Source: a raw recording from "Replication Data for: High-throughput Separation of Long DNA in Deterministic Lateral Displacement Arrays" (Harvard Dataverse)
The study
The authors drive purified, stained DNA of several lengths by pressure through PDMS micropillar arrays, in which sufficiently large objects should be pushed sideways by the pillars while small ones follow the flow. They vary DNA length, concentration and flow speed. There are no cells; motion is passive.

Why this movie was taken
It is one of a pressure series recording where phage T4 DNA (166 kbp) lies across the array outlet, at 23 or 2.3 µg/mL. This is the 23 µg/mL sample (0.26x TE, water as running buffer; above the overlap concentration) at 20 mbar, about 110 µm/s in the gaps. The dilute series used a saltier buffer, so salt differs too. Grey is widefield fluorescence of YOYO-stained DNA; pillars are unstained (pitch about 18 µm, gaps 2.8 µm, row shift 1/50). Sample enters along one side beside DNA-free buffer; flow is inferred to run bottom to top. 10x, 1.6 µm/pixel, 220 consecutive frames 101.7 ms apart (100 ms exposure), 48.84-71.12 s of a 120 s recording. Flow start is unknown. Moving DNA is motion-blurred and apparent motion may be aliased; contrast is fixed, gamma 0.7.

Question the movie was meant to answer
How is the DNA distributed across the outlet at this concentration and pressure, and does that distribution change over time?

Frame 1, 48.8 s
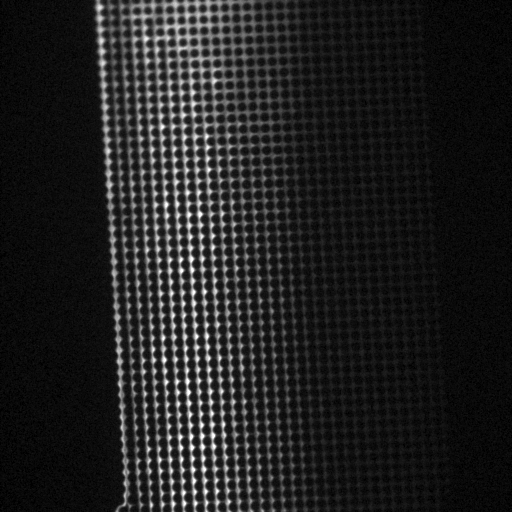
The system is a crowded solution of T4 DNA pushed by pressure through a pillar array. Each molecule is a flexible coil, probably a couple of micrometres across at rest, close to the 2.8 µm gap. With a 1/50 row shift, the usual rigid-sphere estimate for DLD puts the critical size near 0.6 µm, so relaxed coils should be bumped sideways at each pillar, while stretched ones may slip through with the flow. Above overlap the coils interpenetrate, so neighbours can drag on one another and the solution may respond elastically. The movie asks where this leaves the DNA across the outlet, and whether that pattern holds.

DNA already reaches the outlet, unevenly. It fills the lane along one side wall, thins over the next few lanes, then peaks in a broad band several lanes inward and fades by mid-array; the far half carries only a trace. This is a graded spread rather than full collection at one wall. Upstream, DNA lies mainly in streamwise lanes between pillars. Toward the inferred downstream end it also occupies the spaces between successive pillars, behind an oblique border. That could reflect collective, elastic flow or altered coil stretching; one frame cannot tell, nor show whether it is moving.

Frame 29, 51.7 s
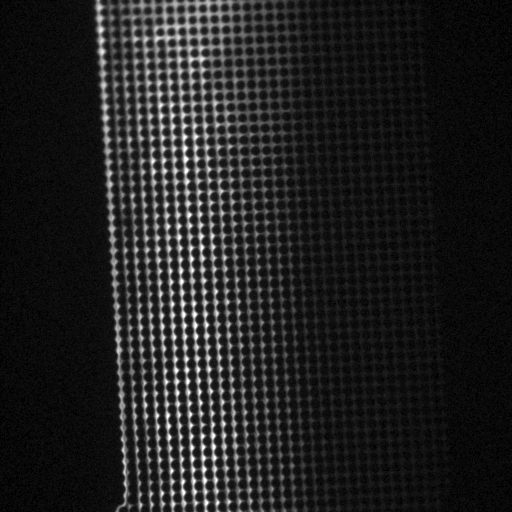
The DNA distribution across the outlet holds over these 2.9 s while the DNA itself streams through it. The wall lane stays filled, the next few lanes stay thin, the peak remains several lanes inward, and the far half stays nearly empty.

Within that profile, DNA-rich and DNA-poor portions travel along the lanes in the inferred flow direction, so the solution is unevenly mixed and its unevenness is carried along. In the upstream half they move at about 65 µm/s; one rich portion in a peak lane advances about eight pillars in 2.6 s. That is below the nominal 110 µm/s in the gaps, as expected because the flow slows in the wider pore between one gap and the next. At this rate material covers about a fifth of the visible array in the interval, so persistence of the profile is tested only briefly.

Toward the downstream end, where DNA also occupies the spaces between successive pillars, portions in the peak lanes slow to roughly 35-50 µm/s. The oblique border stays in the same region while DNA crosses it. This favours a locally maintained flow or coil-stretching state over a front carried downstream, but does not show its cause.

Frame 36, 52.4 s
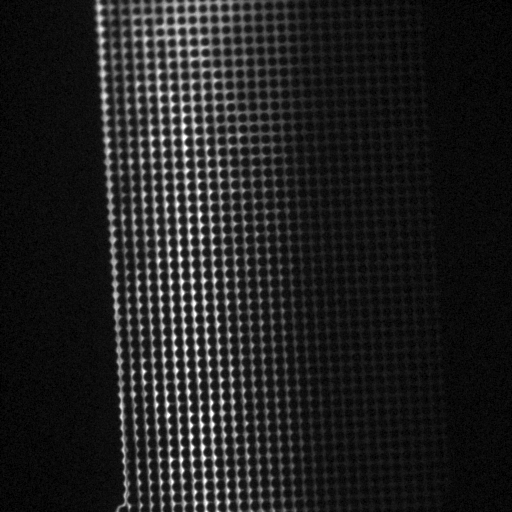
The DNA distribution across the outlet does not change over these 0.7 s, while the DNA in it moves on by only two or three pillars. DNA still fills the wall lane, peaks several lanes inward and fades by mid-array, so this adds little to the case for a steady profile.

Within the peak lanes, gaps brighten and dim because DNA-rich and DNA-poor portions pass them, again at about 65 µm/s in the upstream half. The blur of each exposure smears single molecules but not these longer portions, which keep to their lanes. Near the downstream end the portions advance only about one or two pillars, so gaps there stay bright or dim for longer. That suggests slower passage rather than gaps that are simply refilled at full speed.

In the same stretch, DNA still occupies the spaces between successive pillars, and the oblique border flickers without net advance. That fits a locally maintained state, but the interval is too short to rule out slow drift.

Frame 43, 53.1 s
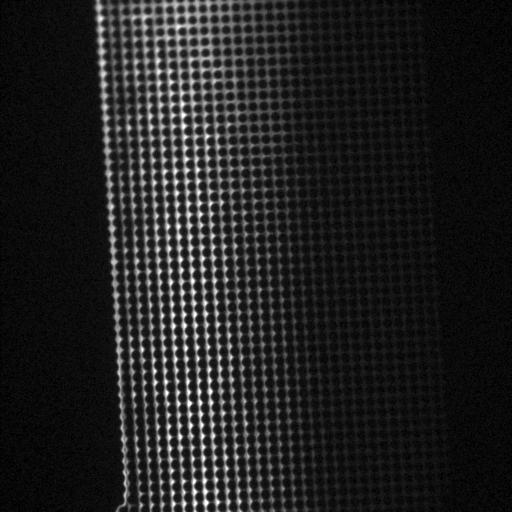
The DNA distribution across the outlet again holds over 0.7 s: the wall lane stays filled, the peak sits several lanes inward, and the far half keeps only a trace. Since the first note, material moving at the observed 65 µm/s or so has covered about a third of the visible array, so the pattern has not yet been tested over a full transit.

DNA-rich and DNA-poor portions keep advancing along their lanes by two or three pillars, and by only one or two near the downstream end. Beyond the oblique border, DNA bridges the spaces between successive pillars throughout, although individual bridges vary. Bridge signal rises from about an eighth of that in the neighbouring lanes upstream to more than half at the downstream end, and passage slows over the same stretch. DNA probably spreads there from the fast lane centres into slow fluid between pillars. In related arrays, concentrated lambda DNA leaves stable depleted zones around pillars as flow rises, and accumulates in vortices between pillars at much stronger flow (PMC10603618); emptied spaces upstream and filled ones downstream may be a mild relative. Blurred molecules cannot show the exchange itself.

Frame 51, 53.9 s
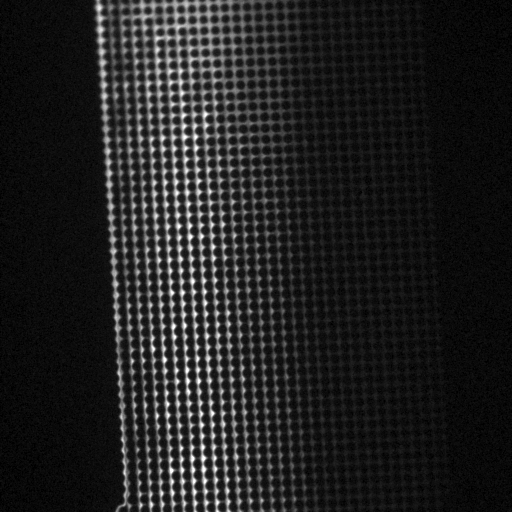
DNA transport along the array is easy to follow here by eye. In the thinner lanes beside the filled wall lane, a small DNA-rich patch with a DNA-poor stretch behind it shifts by three or four pillars downstream. That is about 55-70 µm in 0.8 s, or 70-85 µm/s, slightly faster than the average for these lanes, near 68 µm/s. The pattern moves less than half a pillar per frame and is not itself periodic, so direction and speed are secure despite the repeating pillars.

The oblique border does not travel with this patch. Portions in the peak lanes advance too, at about 64 µm/s upstream but only 35-50 µm/s where DNA bridges the spaces between pillars, while the border itself shifts by only a pillar or so, within its usual flicker. Material thus passes through a locally maintained transition and slows as it does. Whether elastic flow or changed coil shape causes this stays unresolved. Across the outlet, the profile is unchanged, with no progressive shift across the lanes.

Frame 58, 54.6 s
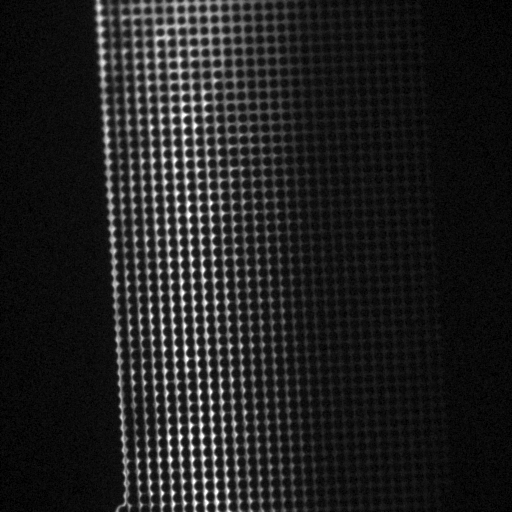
The outlet profile persists while DNA keeps passing through it: the wall lane stays filled, the peak holds several lanes inward, and the far half keeps only a trace. In the 5.8 s since the first note, DNA at the observed lane speeds has covered less than half the visible array, so a full transit has not been tested.

The DNA-rich patch near the wall lane continues downstream by about three more pillars, at about 75 µm/s, fading as it goes. The fading could reflect spreading or mixing into neighbouring DNA. Meanwhile a DNA-rich portion in the peak lanes, inside the bridged region, advances only about one pillar, so neighbouring parts of the same solution pass the outlet at quite different rates.

On the inner flank of the peak, DNA bridges between pillars appear slightly farther upstream than before, but this is within the border's usual flicker. The border still does not move with the patch, consistent with a locally maintained state. Whether elasticity or coil shape sustains it remains open.

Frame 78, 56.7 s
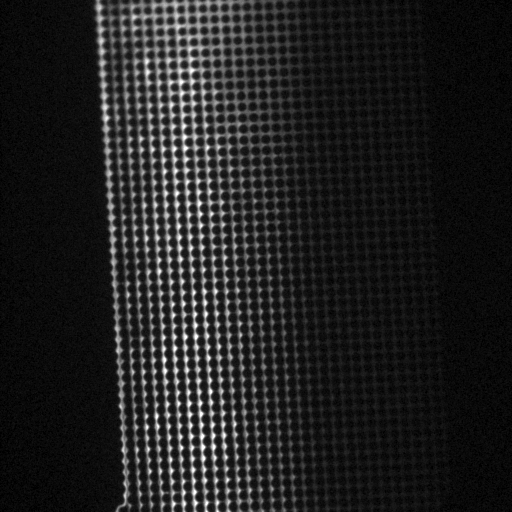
The DNA distribution across the outlet persists: the wall lane stays filled, the peak sits several lanes inward and the far half keeps only a trace. At the observed lane speeds, DNA has covered only about 60% of the visible array in the 7.9 s since the first note. Much of the DNA first seen upstream is therefore still in view, and the profile has not yet outlasted the material that formed it.

Toward the downstream end, DNA-rich portions enter the bridged region. One, in a lane on the wall side of the peak, advances about four pillars in 1.6 s, at nearly 50 µm/s. Another, in the middle of the peak, creeps about three pillars in 2 s, near 30 µm/s, having slowed since it was farther upstream. Their arrival makes the bright streamwise DNA reach farther along while bridges on the inner flank stay put. This is DNA-rich material crossing a transition that wavers in place, not a moving front; the slow lane suggests that flow, or DNA within it, is held back there.

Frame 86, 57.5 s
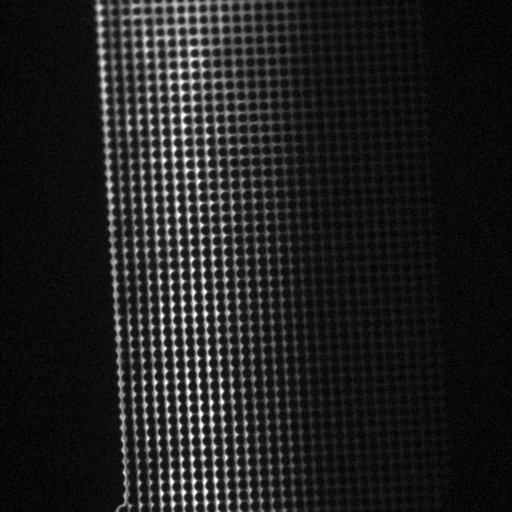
The DNA distribution across the outlet holds as the solution keeps flowing: DNA still fills the wall lane, peaks several lanes inward and leaves only a trace in the far half. At the observed lane speeds, DNA first seen at the upstream end has covered only about two-thirds of the visible array.

The downstream extension of bright streamwise DNA noted last time does not grow into an advancing front. The DNA-rich portion on the wall side of the peak moves on by one or two pillars, toward the exit, while the one in mid-peak stays within about a pillar of where it was. Other portions farther upstream advance at about 65 µm/s, so DNA arrives behind the stalled one faster than it leaves. DNA still bridges successive pillars along the inner flank and beyond the oblique border. This favours DNA-rich portions slowing as they enter a locally maintained region. Brightness alone cannot separate local concentration from coil stretching, so the border's cause remains open.

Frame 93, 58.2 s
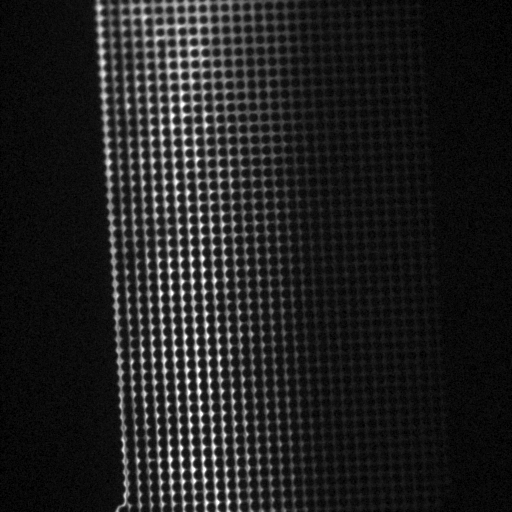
The outlet distribution still holds, with DNA filling the wall lane, peaking several lanes inward and fading by mid-array, so inflow still appears to balance outflow.

Near the downstream end, DNA is crowded both in the peak lanes and in the spaces between successive pillars, in a patch a few pillars long that holds several percent more DNA signal than average. The creeping mid-peak portion moves on by about one pillar in 0.7 s, near 35 µm/s, while a DNA-rich portion in the next lane on the wall side advances about two pillars behind it, at about 60 µm/s. The patch therefore seems to build where faster arriving DNA catches up with slower DNA, rather than from one portion sweeping through. Locally less stretched coils could add to the brightness. Nothing here shows lasting sideways transfer.

On the inner flank, bridges flicker but the oblique border makes no sustained advance. This again fits uneven material passing through a wavering, locally maintained transition, without identifying what maintains it.

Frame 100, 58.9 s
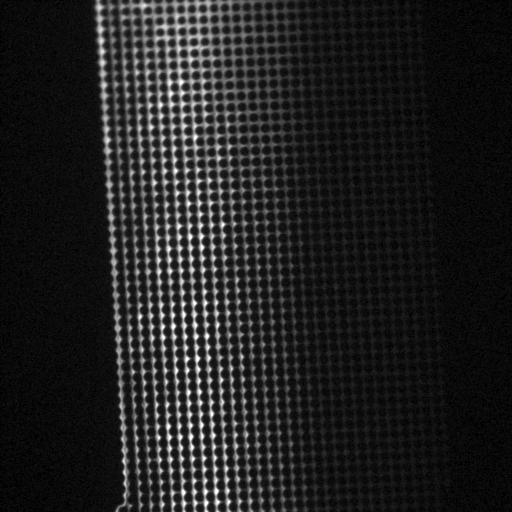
The outlet distribution does not change over this 0.7 s. DNA still fills the wall lane, peaks several lanes inward and leaves only a trace in the far half. At the observed lane speeds, DNA from the upstream end has still not quite crossed the visible array.

Near the downstream end, the DNA-rich area noted last time has not cleared, as expected if its contents creep. The mid-peak portion hardly moves, and passage there averages about 36 µm/s, or one or two pillars in this interval. The neighbouring portion on its wall side advances about two pillars, at 60 µm/s, into the same area. Slow passage and fresh arrival thus both keep it filled, and DNA occupies both lanes and bridges.

Upstream in the peak lanes, local DNA content rises and falls as rich and poor portions pass downstream at about 64 µm/s. Inner-flank bridges flicker, but the oblique border neither advances nor retreats, so what holds it remains unresolved.

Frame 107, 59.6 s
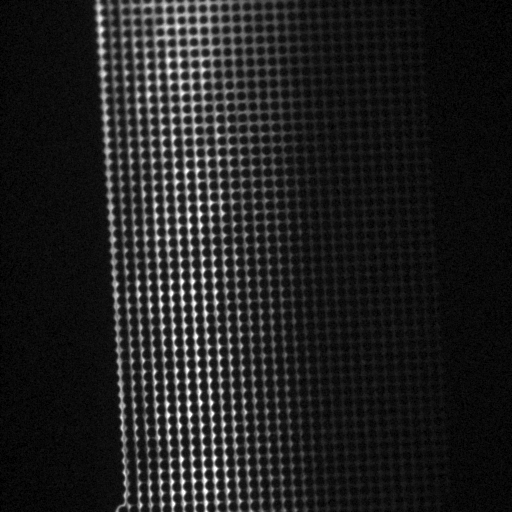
The DNA distribution across the outlet persists through another 0.7 s, as DNA keeps the wall lane filled, peaks several lanes inward and fades by mid-array. Portions upstream advance only two or three pillars in this time, so it extends rather than changes the case for a steady profile.

Near the downstream end, DNA still crowds both the lanes and the spaces between successive pillars. A DNA-rich portion on the wall side of mid-peak comes two pillars farther in, at about 60 µm/s, while its slower neighbour creeps about one pillar, near 35 µm/s. The DNA-rich area has now lasted about 1.4 s, but at such speeds its contents need move only about three to five pillars, so slow passage with continued arrival is enough to explain it.

On the inner side of the peak, streamwise DNA dims in places because a DNA-poor stretch travels through with the flow, approaching the bridged region. The bridges beside it do not reach measurably farther upstream, and the oblique border stays within its usual flicker of a pillar or two.

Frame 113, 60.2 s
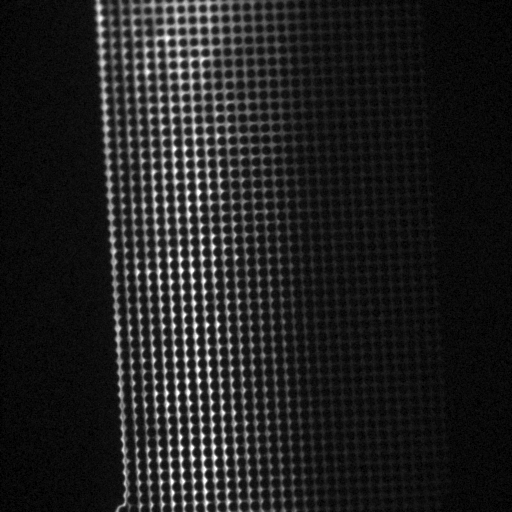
The DNA distribution across the outlet still holds: DNA fills the wall lane, peaks several lanes inward and leaves only a trace in the far half. Near the downstream end, though, the crowded solution becomes patchier. DNA brightens in several gaps and adjoining bridges on the wall side of the peak because DNA-rich portions arrive there in neighbouring lanes at nearly the same time. They advance about two or three pillars in 0.6 s, at roughly 50-80 µm/s, so this is uneven supply from upstream rather than a sudden slowing. Why neighbouring lanes should be rich together is not shown; entangled coils carried as clusters, or uneven loading at the inlet, would both do it.

Farther in, the mid-peak DNA-rich area has now lasted about 2 s, consistent with the slow passage of its contents. The brightening does not establish sideways transfer, since each portion can be followed along its own lane. On the inner flank, bridges flicker without a sustained shift of the oblique border.

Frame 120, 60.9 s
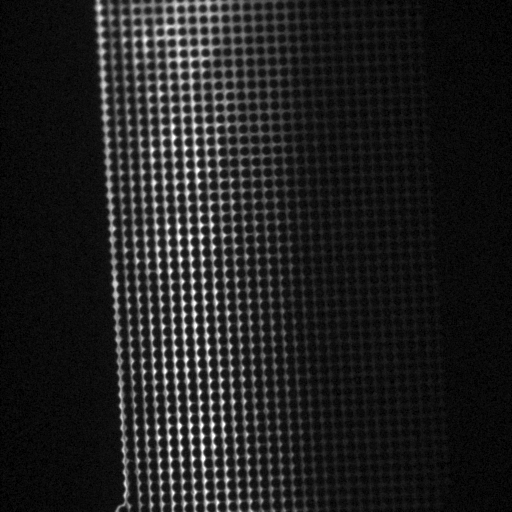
The crowded DNA near the downstream end stays patchy, and its parts move on at different rates. On the wall side of the peak, the DNA-rich portions that arrived last time advance by one to three pillars in 0.7 s, slowing as they near the exit; one falls to about 40 µm/s. The mid-peak portion creeps about one pillar, near 25 µm/s. The DNA-rich gaps and bridges therefore stay bright nearby because their contents leave slowly, not because the same sites are pinned. Exchange with slow fluid between pillars could cause the slowing, but blurred molecules cannot show it.

In the peak lanes just upstream, streamwise DNA keeps advancing into the bridged region while the oblique border only wavers and inner-flank bridges persist. Across the outlet, the filled wall lane, the peak several lanes inward and the nearly empty far half are unchanged, with no progressive shift across the lanes.

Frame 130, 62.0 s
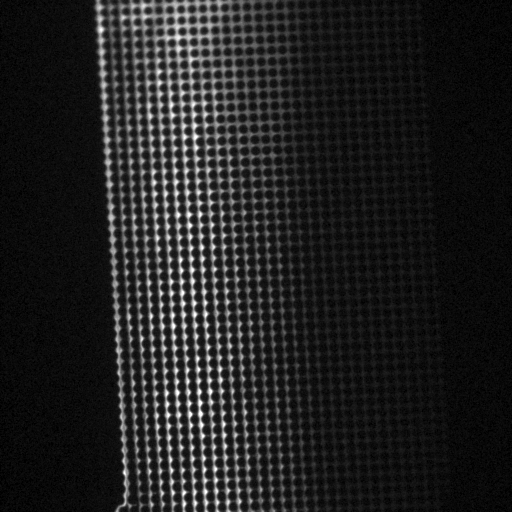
The crowded DNA near the downstream end redistributes because its portions leave one after another. The DNA-rich portions on the wall side of the peak reach the last pillars before the exit, and the gaps and bridges they filled become less prominent over this 1.1 s. The slow mid-peak portion, a few lanes inward, reaches the last few pillars too. Patches here are thus temporary, set by what arrives and how slowly it passes.

Just upstream, a new DNA-rich portion in the peak lanes advances about three pillars, at about 50 µm/s, into the bridged region, while bridges persist on the inner flank. That fits material entering a wavering, locally maintained transition, though coil stretching could alter brightness too. Farther upstream, DNA-rich and DNA-poor portions keep passing at about 64 µm/s. By now DNA in the thin lanes has probably crossed the whole visible array once, and the overall outlet profile still holds: a filled wall lane, an inward peak and a nearly empty far half.

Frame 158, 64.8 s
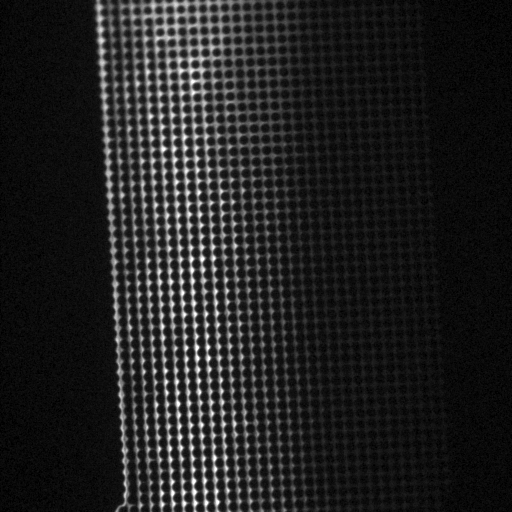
The crowded DNA keeps reorganising where the peak lanes meet the downstream bridged region, while the outlet distribution holds. A DNA-rich stretch of one peak lane moves downstream by about five pillars, roughly 90 µm in 2.8 s. It slows steadily, from about 50 µm/s on entry almost to a halt in the last second, and its brightness strengthens as it slows. Being continuous from frame to frame, it is most simply one portion that is held back, with DNA from behind catching up; entangled coils exchanging with DNA behind pillars would do this. A second portion two lanes farther inward slows in the same stretch.

By the end, DNA around the stalled portion fills the bridges as well as the lanes. The border elsewhere stays within a pillar or two of its earlier place, which suits local wavering rather than a travelling front.

Upstream, portions pass steadily at about 64 µm/s. Since the first note, DNA at the observed speeds has crossed the visible array about once even in the slow peak lanes, so the filled wall lane, inward peak and nearly empty far half are probably sustained by resupply.

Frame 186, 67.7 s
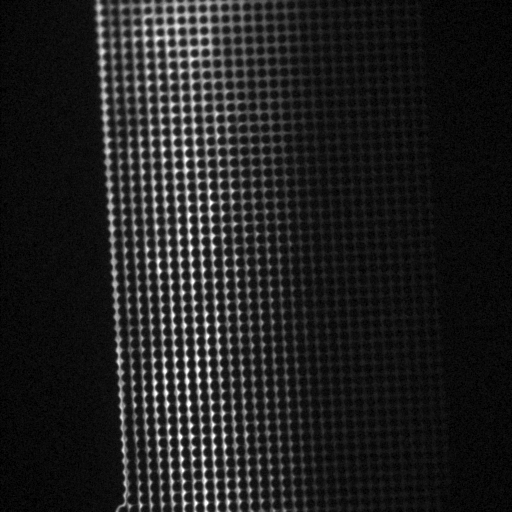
The crowding near the downstream end passes from one peak lane to its neighbours. The DNA-rich portion that stalled last time fades within about 2 s, while DNA builds up a lane farther inward and a few pillars closer to the exit, and bridges there fill too. That new patch creeps only about two pillars in 2.5 s, near 15 µm/s, and its brightest gap reaches almost 40% above its usual level. Coils may have crossed through the bridges from the stalled lane, or DNA arriving along the inner lane may simply have slowed there; blurred molecules cannot tell. Reduced coil stretching could also contribute.

Other portions keep moving meanwhile: one on the wall side of mid-peak advances about four pillars at about 40 µm/s. Just upstream of the patch, DNA still lies mainly in streamwise lanes while inner-flank bridges persist. Farther upstream, portions pass at about 64 µm/s. The filled wall lane, inward peak and nearly empty far half have now outlasted somewhat more than one passage of DNA through the view.

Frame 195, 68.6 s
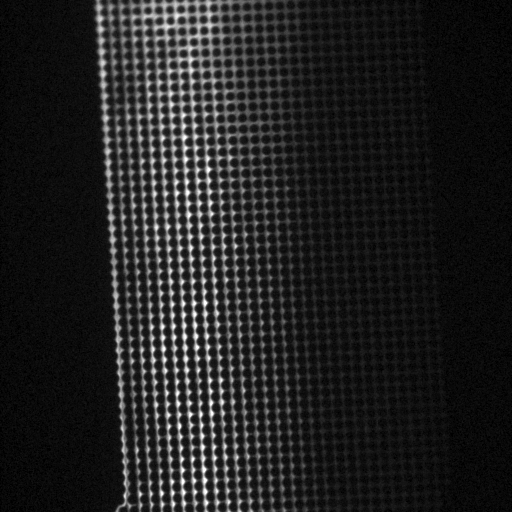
The crowded patch in the downstream peak lanes is moving toward the exit. DNA gathers in the last three or so pillars, filling several adjoining lanes and the bridges between them, while the lanes a few pillars upstream thin out a little. Passage here averages about 36 µm/s, or about two pillars in 0.9 s, so a patch several pillars long can remain in view without being pinned. Coils lingering in slow fluid behind pillars would account for such slow passage.

Upstream of the bridged region, a new DNA-rich portion advances along a peak lane by about three pillars, at 60 µm/s, with a DNA-poor stretch ahead of it. Inner-flank bridges persist, and the oblique border stays within its usual wavering. The filled wall lane, inward peak and nearly empty far half are unchanged, with no progressive shift across the lanes.

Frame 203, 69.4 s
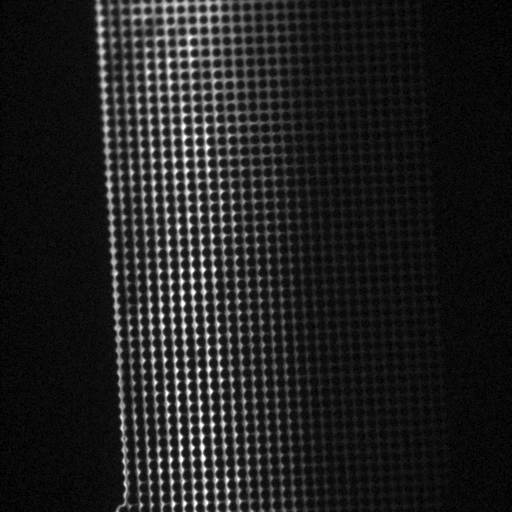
The outlet distribution holds, while part of the crowded patch leaves near the downstream end. The DNA gathered in the last pillars on the wall side and middle of the peak clears, leaving the spaces nearest the exit uneven, whereas DNA on the inner side of the peak stays crowded in lanes and bridges. Passage there is only about 30 µm/s, or one or two pillars in 0.8 s, so slow transit explains what remains.

The brightest gaps now lie a pillar or two farther upstream than before. This is not movement against the flow: the leading DNA has gone out, and other portions are arriving behind it. One on the inner side of the peak advances about two pillars at 40-45 µm/s, and the rich portion farther upstream comes on by two more at about 50 µm/s, behind a DNA-poor stretch.

Farther upstream, DNA-rich and DNA-poor portions pass at about 64 µm/s. Inner-flank bridges persist, and DNA shows no progressive shift across the lanes.

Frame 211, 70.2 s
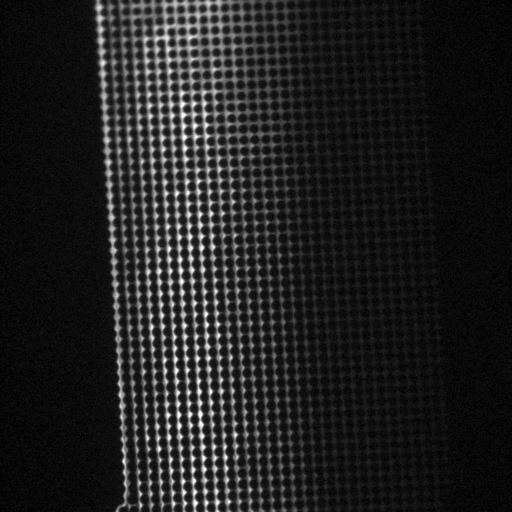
The outlet distribution holds as crowded DNA keeps passing through: DNA fills the wall lane, peaks several lanes inward and leaves only a trace in the far half. At the observed speeds, DNA could have crossed the visible array about 1.3 times in the slow peak lanes since the first note, and somewhat more in the thin lanes, so resupply probably sustains this profile.

Near the downstream end, the crowded patch breaks up. The DNA-poor stretch that followed it has now moved in, dimming the inner peak lanes there, while DNA stays brightest in a few gaps and bridges on the wall side of the peak. That uneven pattern comes from what is passing through; it does not show sideways transfer. Behind the poor stretch, the DNA-rich portion advances about three pillars, at 60 µm/s, toward the bridged region, so bright streamwise DNA now reaches farther downstream. The oblique border stays within its usual wavering, and inner-flank bridges persist.

In the upstream lanes, rich and poor portions keep travelling at about 64 µm/s.

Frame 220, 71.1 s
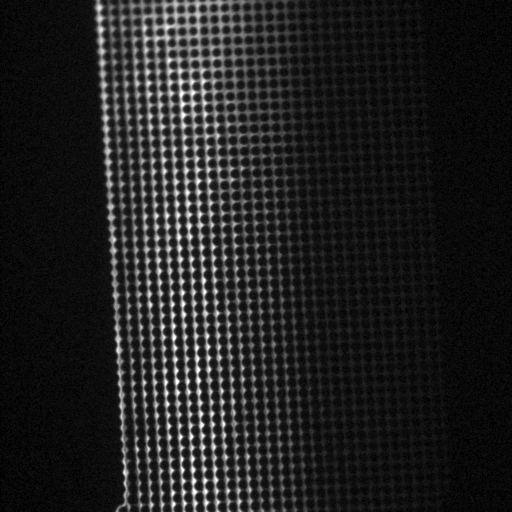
The crowded DNA still feeds the bridged region, and the DNA-rich portion followed in the peak lanes advances another two pillars or so in 0.9 s. It now moves at about 45 µm/s, slower than the 60 µm/s it showed upstream, so it is being held back as it enters, like earlier portions. Nearest the exit, passage falls to about 25-30 µm/s. The innermost of these lanes dims downstream of it, where the DNA-poor stretch lies, leaving the brightest DNA there nearer the wall; this is not demonstrated sideways transfer.

Over the recorded 22 s, DNA at the observed speeds could have crossed the visible array about 1.4 times in the peak lanes, yet it still fills the wall lane, peaks several lanes inward and leaves only a trace in the far half. At this concentration and pressure, the outlet distribution is therefore broad and probably sustained by resupply, with carried fluctuations superimposed. DNA slows and spreads between pillars beyond the oblique border throughout. Whether elasticity, coil stretching or slow exchange behind pillars holds that border remains unresolved, and low salt may contribute.

